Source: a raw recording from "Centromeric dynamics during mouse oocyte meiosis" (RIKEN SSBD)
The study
Confocal time-lapses of mouse oocytes in meiosis, on SUMO, PIAS ligases, Sgo2 and PP2A at centromeres, and on centromeric cohesion.

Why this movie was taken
It belongs to a set of oocytes expressing different tagged SUMO forms or, in one case, probably UBC9, the SUMO-conjugating enzyme. Going by the folder name, this oocyte expresses SUMO3 in its "ga" form, which cannot be conjugated to proteins; other files show the conjugatable "gg" form of SUMO2. Green is the tagged SUMO3; magenta is not named but is probably H2B-mCherry (chromosomes). One field, 30 µm wide, 0.085 µm per pixel; maximum projection of 10 planes 2.7 µm apart, so depth is lost. 112 frames about 6.62 min apart, 0 to 734.4 min from the start of this file; 2 are missing and black. The meiotic stage at the start is not recorded. It is one of two recordings in the session, probably consecutive parts. Whole-field jumps are probably microscope re-centring. Contrast is fixed for this movie alone, so a weak channel can show mostly background; bleaching is uncorrected.

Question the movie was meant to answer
Probably, where is SUMO3 that cannot be conjugated found relative to the chromosomes during oocyte meiosis, and does this change over time?

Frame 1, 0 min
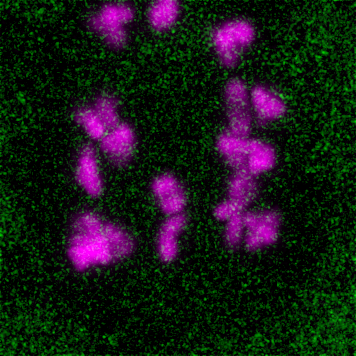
A mouse oocyte in meiosis I normally carries 20 bivalents, pairs of homologous chromosomes joined by crossovers and by cohesin along their arms. The spindle gathers and bi-orients them; separase then cuts arm cohesin so that homologues part, while Sgo2 and PP2A protect centromeric cohesin and keep sister chromatids together until meiosis II. SUMO, a small protein joined to its targets by UBC9 with the help of ligases such as PIAS proteins, is thought to help organise centromeres and chromosomes. The SUMO3 expressed here should be unable to form that bond, so it tests where SUMO goes without conjugation; any enrichment would have to come from non-covalent binding.

The oocyte has probably passed nuclear envelope breakdown and is in early prometaphase I. Its chromosomes, probably marked by H2B-mCherry, are compact, separate bodies a few micrometres long, spread over about 20 µm with no metaphase plate; some overlap in the projection, and some reach the field edge, so I cannot count them. SUMO3-ga forms only a faint, grainy haze, with no convincing foci or coating on the chromosomes. It looks weaker around them than in the outer cytoplasm, perhaps because the forming spindle region holds less of it, but in so weak a channel background could contribute.

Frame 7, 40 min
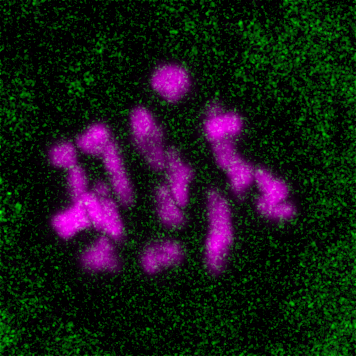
The bivalents are congressing, probably as the meiosis I spindle organises and its microtubules pull on their kinetochores. Over the first 20 min they mostly flank an open centre, which fits the chromosome belt described around the early spindle in mouse oocytes. By 33 min some occupy the middle, though a turning spindle could add to this in projection. The set shortens along one axis, from at least 23 µm to about 18 µm, and the lone outlying chromosome closes much of its gap to the group.

Several bivalents are now slender and roughly parallel along that same axis. This is probably early stretching, with homologues pulled toward opposite poles while arm cohesin holds them together. Others stay compact or tilted and no tight plate exists, so the oocyte remains in prometaphase I, supporting the earlier staging.

SUMO3-ga still shows no convincing foci or chromosome coating, and its weaker zone persists around the chromosomes. Congression has therefore brought no detectable recruitment of this form.

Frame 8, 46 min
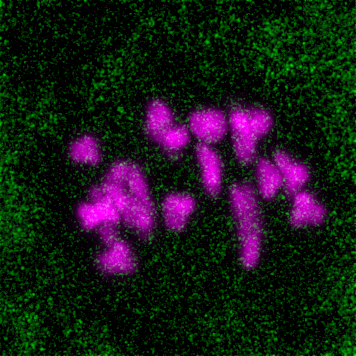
The bivalents keep congressing, and the set is compacting toward a probable spindle equator. Along the axis shared by the slender bivalents it shortens from about 18 to 15 µm, while its width stays near 21 µm. The lone outlier has probably joined the group: a round chromosome of similar size now sits at that edge, some 4 µm closer to its neighbours after allowing for the shared drift. The space at the opposite edge where a compact bivalent lay is also empty, so it has probably moved inward too, although crowding makes its identity uncertain. Inward movement from both sides fits kinetochores and chromosome arms being moved along microtubules.

Fewer bivalents look long and slender, so the earlier stretching was either not sustained or partly an effect of tilt and overlap in projection. Stable bi-orientation is not yet evident, and this remains prometaphase I.

SUMO3-ga still shows only noise-level grain over the chromosomes, with no centromere-like foci.

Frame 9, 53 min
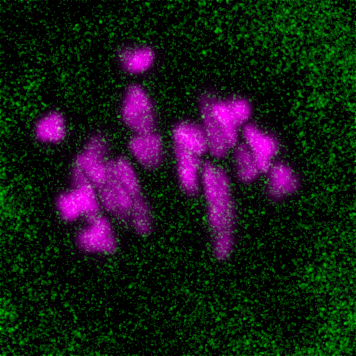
The bivalents are still being shuffled back and forth, with no settled plate, so the compaction I described at 46 min was transient. A compact chromosome now lies beyond the group, roughly 4 µm from its nearest neighbour, and the set again spans about 18 µm along the axis of the slender bivalents, up from 15. It may have been pulled poleward from the upper pair, moving about 3 µm after allowing for shared drift, but 6.6 min between frames leaves its identity uncertain, and it could have entered from outside the imaged depth.

Meanwhile, a broad chromosome has probably moved inward to overlap a slender one near the middle, and the isolated compact bivalent has left its place, probably to a neighbouring group. Such opposing movements fit kinetochores with unstable microtubule attachments, as described in mouse prometaphase I. A few slender bivalents keep their shared orientation, suggesting the spindle axis persists.

SUMO3-ga still shows no chromosome-associated foci.

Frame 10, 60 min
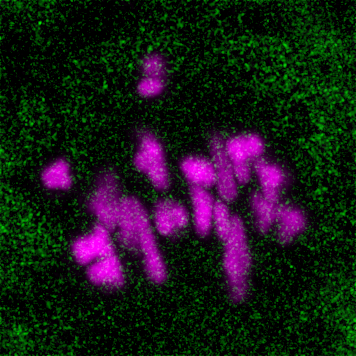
Opposing chromosome movements continue in prometaphase I. The outlying chromosome moves farther out, about 2 µm after allowing for shared drift, leaving it roughly 7 µm centre to centre from its nearest neighbour and stretching the set from about 18 to 21 µm along the slender bivalents' axis. This second outward step supports poleward pulling, probably through unbalanced kinetochore attachments. Two lobes now lie along that axis; they may be homologues of one bivalent that has turned or stretched, though overlap is possible.

Meanwhile, the pair below it has come apart: its lower member moves about 2–2.5 µm toward the middle, while the upper stays near the edge and looks longer. These are most likely two bivalents that had overlapped, rather than homologues separating, because the upper body alone is bivalent-sized. Most other bivalents nearly keep their arrangement, so chromosomes are being moved individually.

SUMO3-ga still marks no chromosome sites, including on the displaced bivalent.

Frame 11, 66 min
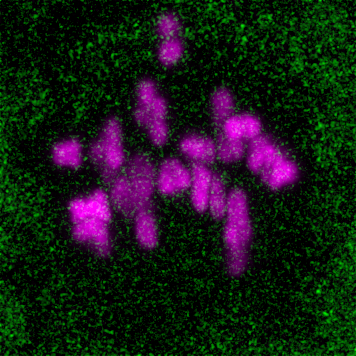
Chromosome movements stay uncoordinated, and the oocyte remains in prometaphase I. The outlying bivalent has stopped its run: after allowing for shared drift it slips about 1.4 µm, mostly sideways, and its nearest neighbour shifts outward about 1 µm, so the gap shrinks slightly to 6–6.5 µm. A halt after two outward steps fits arrival near a pole or a change in its attachments. Its two lobes travel together, supporting one bivalent over chance overlap.

On the opposite flank, bivalents gather into a tighter oblique cluster, the farthest moving inward by nearly 2 µm. Yet the main group, without the outlier, lengthens from about 14 to 17 µm along the slender bivalents' axis and narrows slightly. Spindle elongation could contribute, but individual poleward movements would do the same. Some bodies near the middle have dimmed or shortened, probably through tilting or moving in depth.

SUMO3-ga grain over chromosomes resembles that elsewhere, with no centromere-like foci.

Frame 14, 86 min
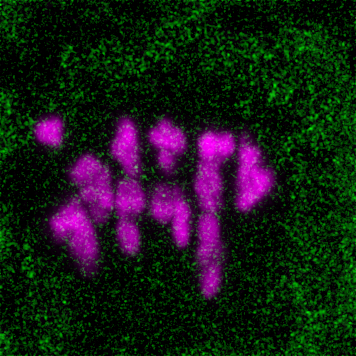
The outlying bivalent has been drawn back toward the spindle middle, so its earlier poleward excursion was reversible. After allowing for shared drift, it moves inward about 2-3 µm per frame, and by 86 min it has probably joined a body at the group's edge, although leaving the imaged depth is possible. Its two lobes spread from about 2 to 3 µm apart along the way. This fits its homologues gaining attachments to opposite poles while cohesin holds them together, though tilt could contribute.

The whole set shortens from about 22 to 15 µm along the slender bivalents' axis, mostly through this return. The cluster on one flank turns from oblique toward that axis, suggesting more bivalents are bi-orienting. Yet bivalents still lie in uneven tiers, and the compact one on the other flank shifts about 3 µm outward and stays there. The oocyte remains in prometaphase I.

SUMO3-ga still forms no consistent chromosome foci, including on the returning bivalent.

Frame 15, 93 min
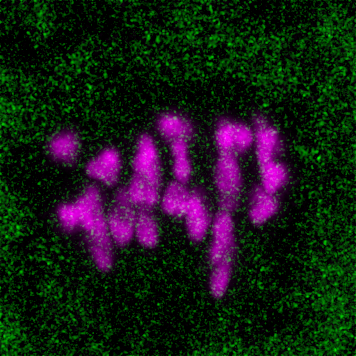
Individual bivalents are being repositioned while the set keeps its overall size, about 15.5 µm along the slender bivalents' axis and 20 µm across. Prometaphase I therefore continues without a plate. No chromosome breaks away again, so the compaction from the outlier's return has held for one more frame.

After allowing for shared drift, the isolated compact bivalent and a slender one near it each move about 1.5 µm inward along that axis, and the slender one now overlaps its partner below. Nearby, a two-part body lengthens from about 4.5 to 6 µm with a narrow waist. It may be a bivalent whose homologues are being pulled toward opposite poles while cohesin holds them, though tilt or overlapping bivalents could look similar. On the far flank, a compact cluster opens into three aligned lobes, probably overlapping bivalents sliding apart rather than homologues separating, since the other bivalents show no coordinated split.

SUMO3-ga grain still forms no centromere-like foci, even on the stretched bodies.

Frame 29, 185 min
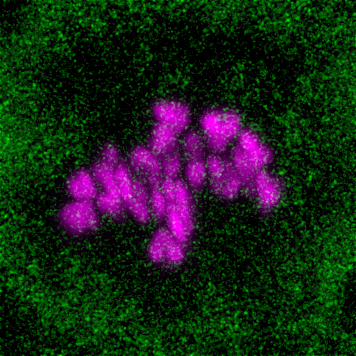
The oocyte stays in prometaphase I for another 92 min, with bivalents still being rearranged and neither a stable plate nor coordinated homologue separation visible. The isolated compact bivalent remains apart until about 126 min, then has probably joined the nearby flank group by 139 min. Around 126-139 min the bivalents form two tiers around an open centre, possibly a belt seen partly side-on, but by 172-185 min several occupy the middle.

The longest slender bivalent stays about 7 µm long until 152 min, then appears to shorten to about 5.5 µm as it moves beside others near the middle, through relaxation or tilt. Several slender bivalents lean together by 172-185 min, so the spindle has probably turned or tilted. The set spans about 14 µm along its former axis, little less than before, suggesting that alignment, rather than chromosome capture alone, remains unfinished.

The SUMO3-poor zone around the set stands out more, because SUMO3-ga haze brightens in the outer cytoplasm while the signal beside the chromosomes barely changes until about 180 min. The zone is wider than the chromosome set, so it probably includes the spindle and cytoplasm around it. Faint speckle over chromosomes forms no reproducible centromere-like foci and could include bleed-through.

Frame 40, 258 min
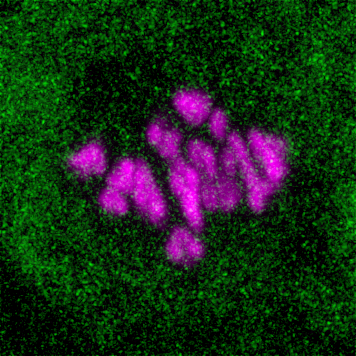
The bivalents make their best approach to a plate so far, then partly lose it. By 232-245 min most lie side by side as parallel slender bodies, and the main group, without outliers, shortens to about 10-12 µm along their axis. This fits many bivalents bi-orienting under opposing pulls while cohesin holds homologues together.

Alignment is held up by a few bivalents. One, near the edge at 185 min, travels outward to about 5.5 µm from its nearest neighbour by 225 min, lingers, then returns to about 2.5 µm by 258 min. This second reversible excursion suggests that kinetochore attachments are still being corrected. At the opposite edge, a two-lobed body, probably a bivalent, remains offset. By 258 min a flank bivalent has separated from the group and several slender ones lean together, probably through spindle tilt. The oocyte is still in late prometaphase I, with no coordinated homologue separation.

SUMO3-ga haze begins to fill the poor zone around the set: beside the chromosomes it is about half as bright as the outer cytoplasm at 185-199 min and about 70% as bright by 258 min, on the display scale. The bivalents are still on the meiosis I spindle, so the zone is fading without spindle loss. Over the chromosomes SUMO3-ga forms no reproducible foci even when they are stretched and aligned.

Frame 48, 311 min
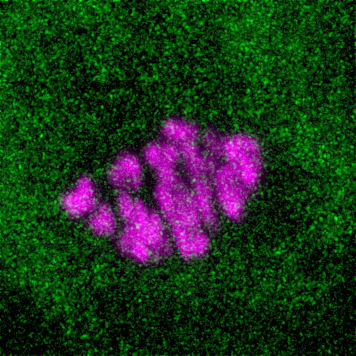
The oocyte draws its misaligned bivalents closer to the spindle equator, so alignment improves again, though it is still in late prometaphase I. The outlier resumes moving outward, reaching about 5 µm from its nearest neighbour at 278 min, then approaches unevenly and touches the main group by 311 min. This renewed outward step before recovery supports continuing correction of its kinetochore attachments.

At the opposite edge, the two-lobed body reaches the ends of the flank bivalents by 284 min and later becomes hard to tell from a crowded cluster there. The set therefore shortens along the spindle axis from about 15 to 12 µm. Many bivalents stay slender and parallel, probably under opposing pulls resisted by cohesin. Three compact bodies remain beside the main group on one flank, perhaps bivalents seen end-on or still uneven in alignment. No coordinated homologue separation is visible.

SUMO3-ga haze keeps spreading into the once-poor zone and is nearly as bright beside the bivalents as farther out by 298-311 min. It remains slightly dimmer over the chromosomes themselves, and scattered speckle there changes from frame to frame, giving no sign of centromeric recruitment as alignment improves.

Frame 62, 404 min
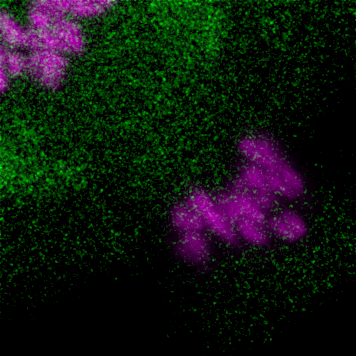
The oocyte reaches metaphase I and goes through anaphase I. Between 324 and 351 min the outlying bivalents are drawn in, and by 357 min nearly all lie in parallel in one band, about 16 µm long and 9 µm thick including offset edge bodies. From 377 to 390 min the cell edge comes from about 12 to 8 µm from the chromosomes, on the side where the polar body later forms. This fits the spindle nearing the cortex, as mouse oocytes do before anaphase I [PMC6168559], though turning could add to it in projection.

At 390 min the band broadens, and at 397 min it suddenly opens into a hollow, roughly 16 by 14 µm array of shorter bodies, more than 25 of them distinguishable, with a dip in chromatin across the middle of the spindle axis. Homologues have probably just let go. By 404 min there are two sets about 22 µm apart, one partly outside the field. Such a fast, coordinated split fits APC/C activating separase, which cuts arm cohesin; Sgo2-PP2A should still hold sisters together, but they are not resolved. The outer set lies in a cytoplasmic bulge, probably the forming first polar body, and its dimness probably reflects depth.

By 331-351 min SUMO3-ga haze is about as bright beside the bivalents as elsewhere in the cytoplasm, so the poor zone has gone before anaphase. SUMO3-ga fills the bulge faintly but forms no reproducible foci on either set, so anaphase brings no visible recruitment.

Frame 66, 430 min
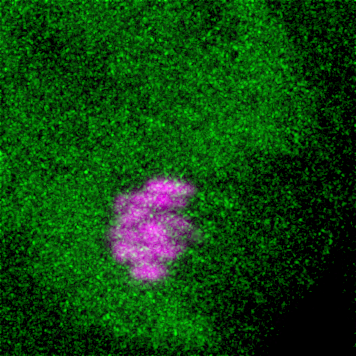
The oocyte is completing its first meiotic division and probably sealing off the first polar body. The chromosome sets move farther apart, from about 22 µm to at least 26 µm by 410 min. A SUMO3-poor cleft, absent along the line between the sets at 404 min, separates two cytoplasmic compartments by 410 min and stays clear through 423 min, most likely where the cleavage furrow, built from cortical actin and myosin, has pinched in. Closure itself is not visible. The polar-body chromosomes then leave the field, but at 410 min they are nearly as bright as the retained set, so their earlier dimness fits depth rather than less chromatin.

The retained chromosomes draw together, from loose lobes about 10 µm across to a clump about 7 by 9 µm by 430 min. They stay condensed, as expected in mouse oocytes, which go to meiosis II without an interphase nucleus.

A dimmer SUMO3-ga zone surrounds the retained set at 410 min; by 430 min the haze reaches close to the clump on its cytoplasmic side, perhaps because the anaphase spindle has been remodelled, though re-centring and focus could contribute. Speckle over the chromosomes still forms no reproducible foci.

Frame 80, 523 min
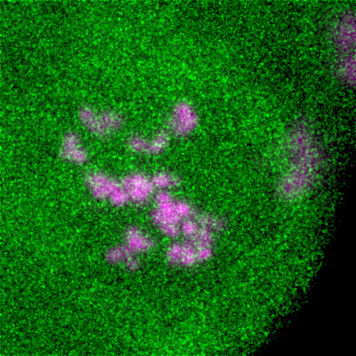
The retained chromosomes break out of their post-anaphase clump and spread, most likely as the oocyte enters prometaphase II and starts a second spindle. Until 476 min they stay together, the clump only lengthening from about 9 to 11 µm while finger-like chromosomes fan out on the side facing the polar-body chromosomes. By 490 min they form an arc about 14 µm long, and by 509-523 min separate bodies cover roughly 14 by 14 µm. Loss of clustering and pulling by new microtubules could drive this, though spindle turning may add to it. The bodies are probably dyads, sister pairs held by Sgo2-PP2A-protected centromeric cohesin, but overlap prevents checking that sisters remain joined. They never decondense.

Two dim, diffuse chromosome groups reappear toward the cell edge, probably the polar-body set, partly outside the imaged depth.

SUMO3-ga haze now extends between the dispersed chromosomes, with less evident exclusion. Speckle over them remains no brighter than the surrounding cytoplasm and forms no reproducible foci.

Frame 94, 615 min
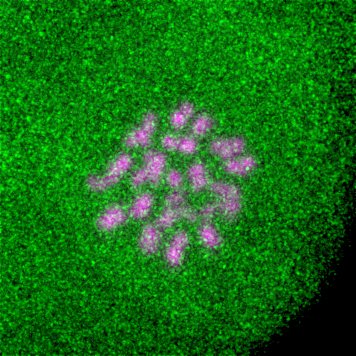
The oocyte is organising its meiosis II chromosomes, probably into a metaphase II plate seen along the spindle axis. Its loose strings of chromosomes break into scattered bodies by 556 min, crowd briefly at 569 min, then settle from 582 min into an evenly spaced rosette about 14 µm across. The arrangement largely persists from 602 to 615 min, which fits microtubule attachments becoming more balanced. A rounded prometaphase II set could look similar because depth is lost.

Roughly 20 bodies, each 2-3 µm long and many two-lobed, are now distinguishable. This approximate number fits dyads whose sisters are still joined by Sgo2-PP2A-protected centromeric cohesin; complete separation would give about 40 chromatids.

Beyond a SUMO3-poor cleft, the probable polar-body chromosomes also appear as separate condensed lumps at 556-569 min before leaving the field, supporting their earlier identification.

SUMO3-ga haze still fills the spaces between dyads. A bright speck on a single dyad at 615 min is no stronger than grain in the nearby cytoplasm, so there is no centromeric pattern.

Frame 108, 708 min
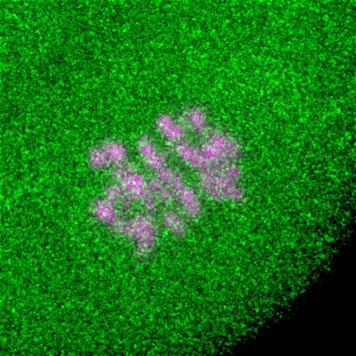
The oocyte keeps its meiosis II rosette until about 648 min, then rearranges it, most likely because the spindle turns or tilts. By 662 min the even spacing has broken into strings and clusters, and by 708 min many chromosomes are slender and share one orientation. This fits dyads seen more from the side, with sister centromeres pulled toward opposite poles while cohesin holds them together.

A fully side-on metaphase II plate should be a thin band, yet the set still covers about 10-11 µm along the slender bodies' axis and 13 µm across it. The tilt is therefore partial or alignment has loosened, so the end-on plate I favoured at 615 min is less certain; prometaphase II remains possible. Crowding prevents a new count, so early loss of sister cohesion cannot be excluded, but no coordinated split into two sets is visible.

SUMO3-ga still forms no centromere-like foci, and the bright speck seen at 615 min does not persist.

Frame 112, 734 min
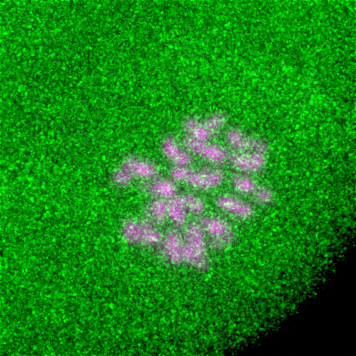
The oocyte is still organising its meiosis II chromosomes, with no anaphase II by the end of this file. From 715 to 728 min a gap divides the set into two groups, but it runs parallel to the slender dyads rather than across them and does not widen. By 734 min the chromosomes are more evenly spaced over about 13 by 13 µm, so this was rearrangement, not sister separation. Many dyads keep a shared but less steep slant, so the spindle has probably turned or tilted back toward an end-on view. Prometaphase II remains possible because depth is lost.

Around 20 bodies, about 3 µm long, are again distinguishable. This argues against wholesale early loss of sister cohesion, though overlap could hide single chromatids.

SUMO3-ga remains a cytoplasmic haze between dyads; pale specks on a few vary between frames. From prometaphase I to the assembled meiosis II set, this non-conjugatable form shows no detectable centromeric enrichment. That is consistent with a need for conjugation: conjugatable SUMO2-gg in another oocyte of this session does coat the chromosomes after anaphase I, although it is a different SUMO and weak signal limits sensitivity here.

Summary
The oocyte completes meiosis I and assembles its meiosis II chromosomes without reaching anaphase II. Until about 311 min it is probably in prometaphase I: bivalents congress, and at least two make reversible excursions (53-86 and 185-311 min), as expected if unstable kinetochore attachments are being corrected. Most lie parallel by 232-245 min, partly lose that order, then form a metaphase I band by 357 min.

The cell edge comes nearer the chromosomes from 377 to 390 min, fitting movement to the cortex. At 397 min the band opens into a hollow array of shorter bodies, probably anaphase I onset, and by 404 min there are two sets about 22 µm apart, fitting separase cutting arm cohesin. A cleft, probably the cleavage furrow, is clear by 410 min as the first polar body forms. The retained chromosomes clump by 430 min and, still condensed, spread by 509-523 min. About 20 bodies are distinguishable at 602-615 and 734 min, consistent with dyads kept joined by centromeric cohesin, which Sgo2-PP2A is known to protect. The spindle itself, kinetochores and cohesin are unlabelled, so these mechanisms are inferred.

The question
The movie answers partly. SUMO3-ga stays in the cytoplasm, with no reproducible centromere-like foci or chromosome coating in prometaphase I (0, 60, 185 min), after anaphase I (430 min) or in meiosis II (734 min). What changes is the surrounding haze: it is weaker around the bivalents early, most clearly at about 130-180 min, fills that zone by 331-351 min, and is much brighter between dyads by 734 min.

The interval after anaphase I is the most telling. In an oocyte from the same session expressing conjugatable SUMO2-gg, the chromosomes become two to three times brighter than their surroundings soon after anaphase I and later carry separate bright spots, whereas SUMO3-ga over the chromosomes equals its surroundings. In meiosis I that SUMO2-gg oocyte is itself only weakly enriched, so absence there says less. The result is consistent with chromosomal SUMO needing conjugation, but only a matched SUMO3-gg control could show it, and projection and the lack of a centromere marker could hide small pools.

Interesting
1. Cytoplasmic SUMO3-ga rises strongly between 0 and 734 min, and also rises late in a second SUMO3-ga oocyte. It may accumulate by continued translation of injected mRNA. A changing imaging depth could contribute, but chromosome brightness is nearly steady to 357 min while the haze beside the chromosomes doubles. I am confident of the rise, not its cause. Calibrated single-plane imaging with cycloheximide would test it.

2. The SUMO3-poor zone around the chromosomes fades from about 185 min and is gone by 331-351 min, while bivalents are still aligning, so losing the meiosis I spindle cannot explain it. Membranes and organelles surround that spindle in mouse oocytes [PMC6959240], and their rearrangement or a change in depth might alter where SUMO3-ga can spread. A second SUMO3-ga oocyte lacks the zone at comparable times, so it may not be general. Confidence is low. Single planes with labelled tubulin and endoplasmic reticulum, and an inert fluorescent protein of similar size, would separate these.

3. Anaphase I follows about 50 min after the stray bivalents rejoin (324-351 min). The spindle checkpoint might be delaying it: a single bivalent can delay anaphase in half-sized mouse oocytes [PMC3220673], yet division is reported to be unaffected by rare misaligned bivalents [PMC3898714]. One oocyte shows only sequence, so confidence is low. Mad2 and securin reporters, with Mps1 inhibition while a bivalent is astray, would test this.

